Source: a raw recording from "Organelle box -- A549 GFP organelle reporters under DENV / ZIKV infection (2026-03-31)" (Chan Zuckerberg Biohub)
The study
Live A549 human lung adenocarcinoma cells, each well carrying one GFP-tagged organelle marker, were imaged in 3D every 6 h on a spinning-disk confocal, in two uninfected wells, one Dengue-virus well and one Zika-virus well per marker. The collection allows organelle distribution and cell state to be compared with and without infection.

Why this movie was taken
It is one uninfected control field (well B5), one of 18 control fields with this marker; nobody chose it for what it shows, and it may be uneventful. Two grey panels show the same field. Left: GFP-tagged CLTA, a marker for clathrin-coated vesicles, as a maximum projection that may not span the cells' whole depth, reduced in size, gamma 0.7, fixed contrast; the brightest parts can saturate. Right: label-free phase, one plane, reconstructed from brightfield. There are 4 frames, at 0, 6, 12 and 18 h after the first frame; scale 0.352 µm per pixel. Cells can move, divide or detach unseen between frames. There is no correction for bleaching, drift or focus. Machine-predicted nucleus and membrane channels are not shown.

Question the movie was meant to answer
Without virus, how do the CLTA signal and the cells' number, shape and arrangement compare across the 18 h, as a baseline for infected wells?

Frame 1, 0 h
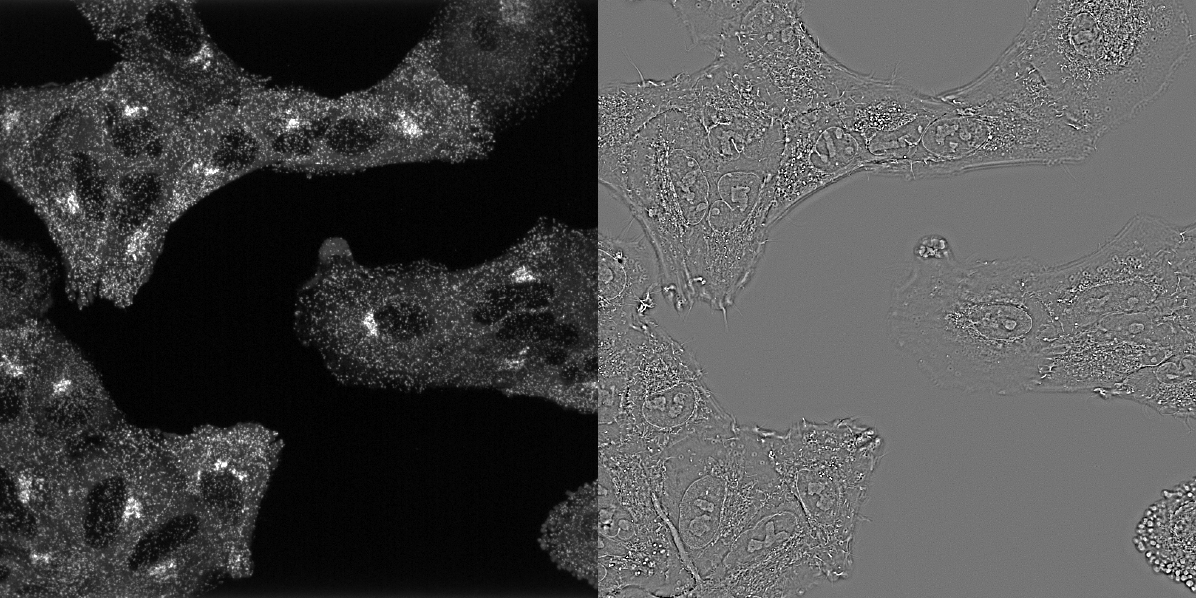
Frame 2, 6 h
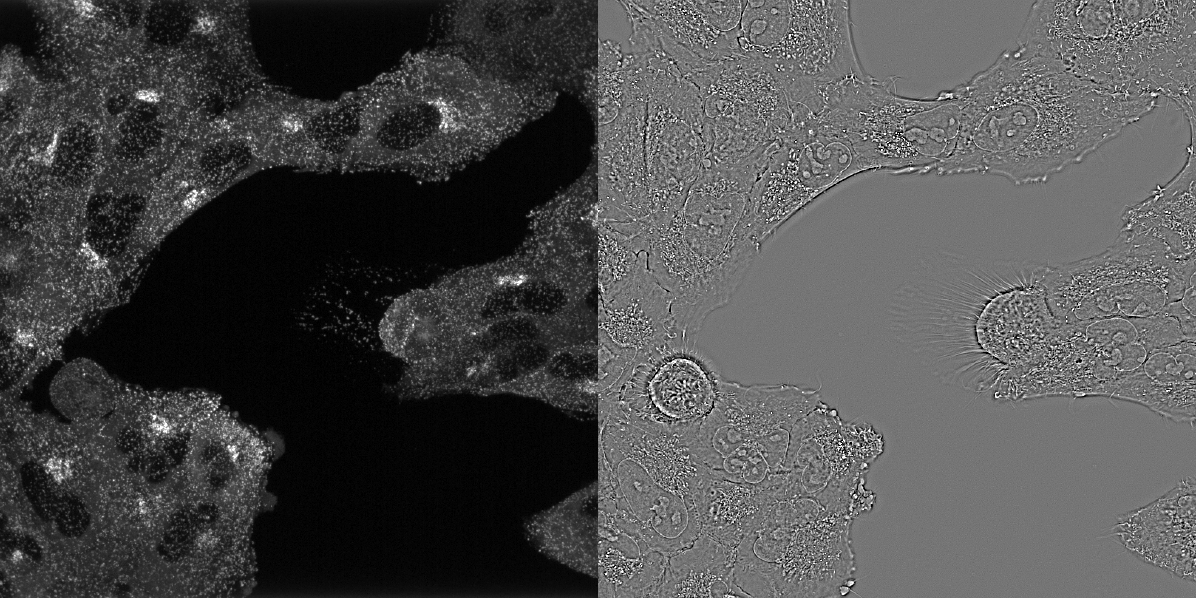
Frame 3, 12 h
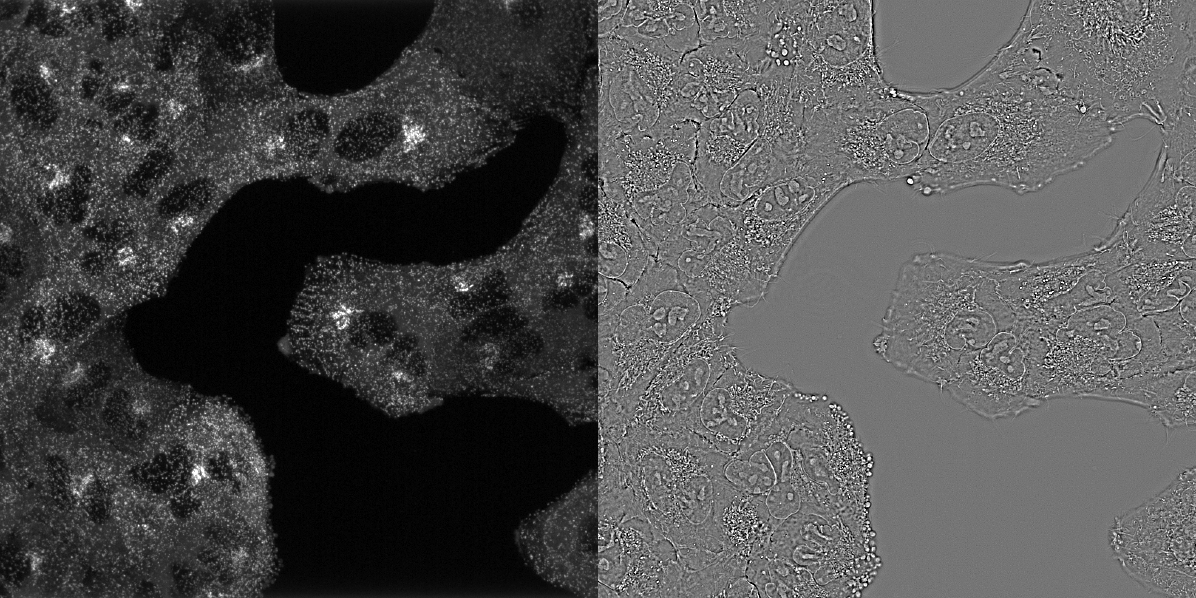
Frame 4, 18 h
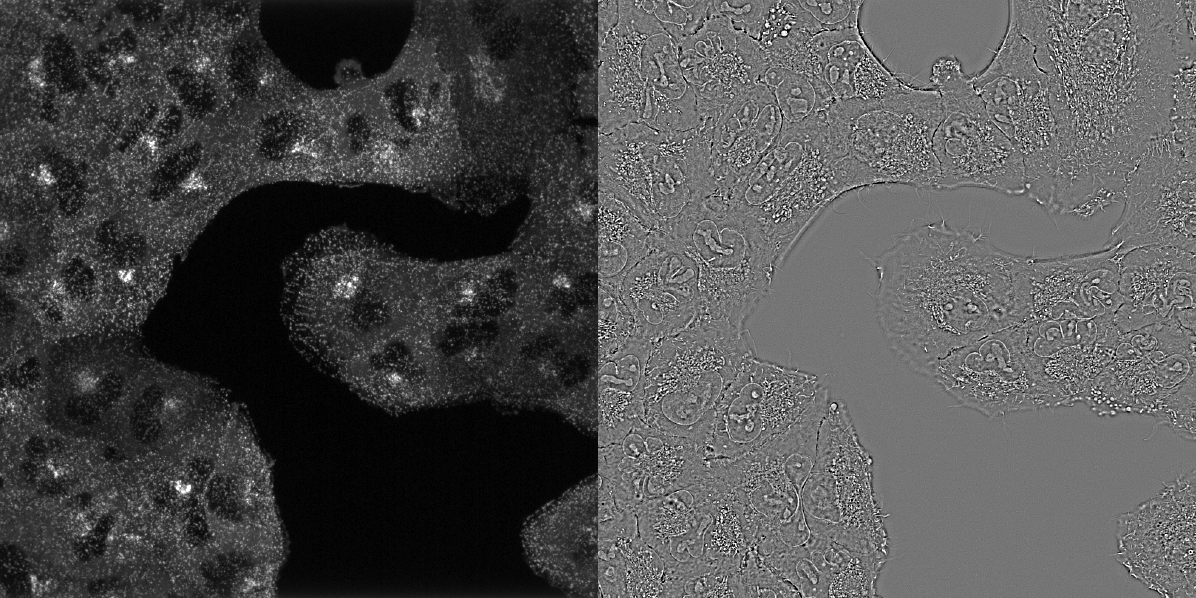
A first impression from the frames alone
CLTA puncta left on the retraction fibres of a rounding cell. At 6 h discrete CLTA puncta cover a fan of fine fibres that reaches the line held by the spread cell's margin at 0 h. Mobile clathrin pits would be expected to leave with the retracting membrane, so these puncta suggest clathrin held on anchored membrane. Long-lived adhesion-associated clathrin lattices are one candidate. Migrasome-like swellings that trap cytosolic CLTA are another. The puncta and fibres are seen; the structure's identity is inferred.

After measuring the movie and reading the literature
Clathrin spots stay behind as one cell rounds
In one of six rounded or retracting lung-cancer cells measured, about a hundred spots of the coat protein clathrin lay on the thin fibres left tying the cell to the dish, and more of them than chance lay where clathrin spots were seen six hours before or after.

What could not be tested comes first. Whether the puncta are clathrin lattices, stalled pits or trapped cytosol needs a second marker or EM, and whether the same clathrin persisted needs minute-scale imaging; neither exists here. The dense fan was seen in 1 of 6 rounded or retracting cells measured, and in 0 of 5 other movies; the other five had 7-28 puncta per 1000 µm² of fibre against 108. They are not matched in stage, fibre length or infection.

In that one cell the first reader's observation is right. At 0 h it is spread at the free tip of the island; at 6 h it has rounded and fine fibres cross the ground it vacated. About 110 CLTA puncta lie in the fan, 95 per 1000 µm² against under 1 in far background. They sit on the fibres: phase ridge strength beats all 2000 sideways jitters, and fibre between puncta is nearly GFP-dark. Saturation, camera pattern and channel offset do not explain them. The maximum projection cannot create such a fan, but could hide sparse ones elsewhere.

The inference that clathrin was held on anchored membrane gains part support. At drift shifts fixed by the rest of the field, 48% of fan puncta have a partner at 0 h, 37% at 12 h and 36% at 18 h; jitter gives 17-18%. The excess is two to four times that of ordinary puncta. The 0 h match is strong. The later ones barely exceed the largest value of a stricter rigid null (0.373 against 0.364; 0.364 against 0.345), and a free-shift scan did not separate them from control regions. Only 24% of 0 h puncta match at 6 h, and matches at 0 and 12 h occur together no more than independent rates predict. Clathrin could have left and returned to a lasting adhesion.

Mitosis is likely but inferred: the perinuclear CLTA cluster and nuclear void vanish at 6 h and two abutting nuclei lie at the tip at 12 h. A line of CLTA puncta on bare substrate through four frames of another control field keeps membrane remnants as a rival.

No paper accompanies the record. The nearest paper opened, PMC10920918, reports that in C2C12 clathrin completely dissociated from adhesions anchoring mitotic retraction fibres and re-associated on respreading. Site memory itself is known. What is left as new is clathrin puncta on the fibres of one A549 cell. Two Lock papers most likely to bear on it were not read.

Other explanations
1. Membrane swellings or migrasome-like beads trapping cytosolic CLTA, about 0.3. For: thin fibres would look GFP-dark anyway; in uninfected1_7 a line of CLTA puncta on bare substrate lasts all four frames with no visible cell. Against: beads formed only on retraction should not match 0 h puncta above chance, unless both mark the same adhesion sites. Not testable without a cytosolic marker.
2. Ordinary coated pits or vesicles stalled on fibres and later removed, about 0.25. For: time since rounding unknown; puncta dimmer than the neighbour's; 12 and 18 h matches barely exceed the rigid null. Against: the 0 h match.
3. Camera pattern, bleed-through, debris or display artefact, below 0.03: near-empty background, no saturation, matches follow field drift rather than zero shift.
4. Interphase retraction or detachment rather than mitosis: about 0.15; concerns the cell and can go with any of 1-2 or the lead.
Projection: the archive's reduced maximum projection can merge puncta at different heights, blur small shapes to spots and miss planes below or above its range. It cannot by itself create a fan confined to fibres on an empty background, but it can hide fibre puncta in other cells, so sparse fans elsewhere are not proof of absence. Six-hour sampling, the single phase plane and selection of this cell by the first reader also limit the claim.

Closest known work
Nearest opened: PMC10920918 (Nat Commun 2024). TIRF of C2C12 with clathrin light chain, β5 integrin and stonin1. Same: mitotic rounding, retraction-fibre sites, clathrin at the sites after respreading. Differs: clathrin 'completely dissociated' from sites outside the small attached area and returned on respreading; here puncta are on the fibres of one A549 cell. Captions of its Fig. 3e,f are the direct comparison; it also reports hardly any AP2 on migratory retraction fibres. Left as new: clathrin puncta on the fibres themselves, in one A549 cell.
PMC13522860 (opened at passages; review): clathrin-associated reticular adhesions persist in mitosis and give spatial memory, so site memory is not new. No A549 fibre puncta in the passages read.
PMC9234671 (opened at passages): cites β5 in retraction fibres lacking vinculin (Lock 2018).
PMC10225744, PMC5511353, PMC3924242 and PMC13400153 (opened at search terms): flat lattices or mitotic clathrin; nothing on fibre clathrin found with the terms used.
PMC6605790 (Lock 2019): could not be opened. Lock 2018: not found in the searches, not read; either may contain this.
PMC10397319, PMC5674152, PMC9950420: openings only; migrasomes on retraction fibres, basis of rival 1.

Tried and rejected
Whole-panel phase registration for drift gave implausible jumps; drift from non-fan puncta was used instead. Nearest neighbours showed no radial alignment (mean 46°, random 45°). Pixel cross-correlation 0 to 12 h showed no match at small shift; 0 to 6 h peaked at (0,-2) and 6 to 12 h at (2,-1). The free-shift scan did not separate the 12 and 18 h matches from control regions. Of the 6 h fan puncta, 18% had both a 0 h and a 12 h partner, the product of the two separate rates (0.48 × 0.37), so there is no sign that one subset is retained throughout. Matched 0 h puncta were only slightly brighter than unmatched (0.081, 0.075). Summed signal of the uninfected1_7 remnant rose because its box caught approaching cells, so it was not used. An earlier script failed on a library option.

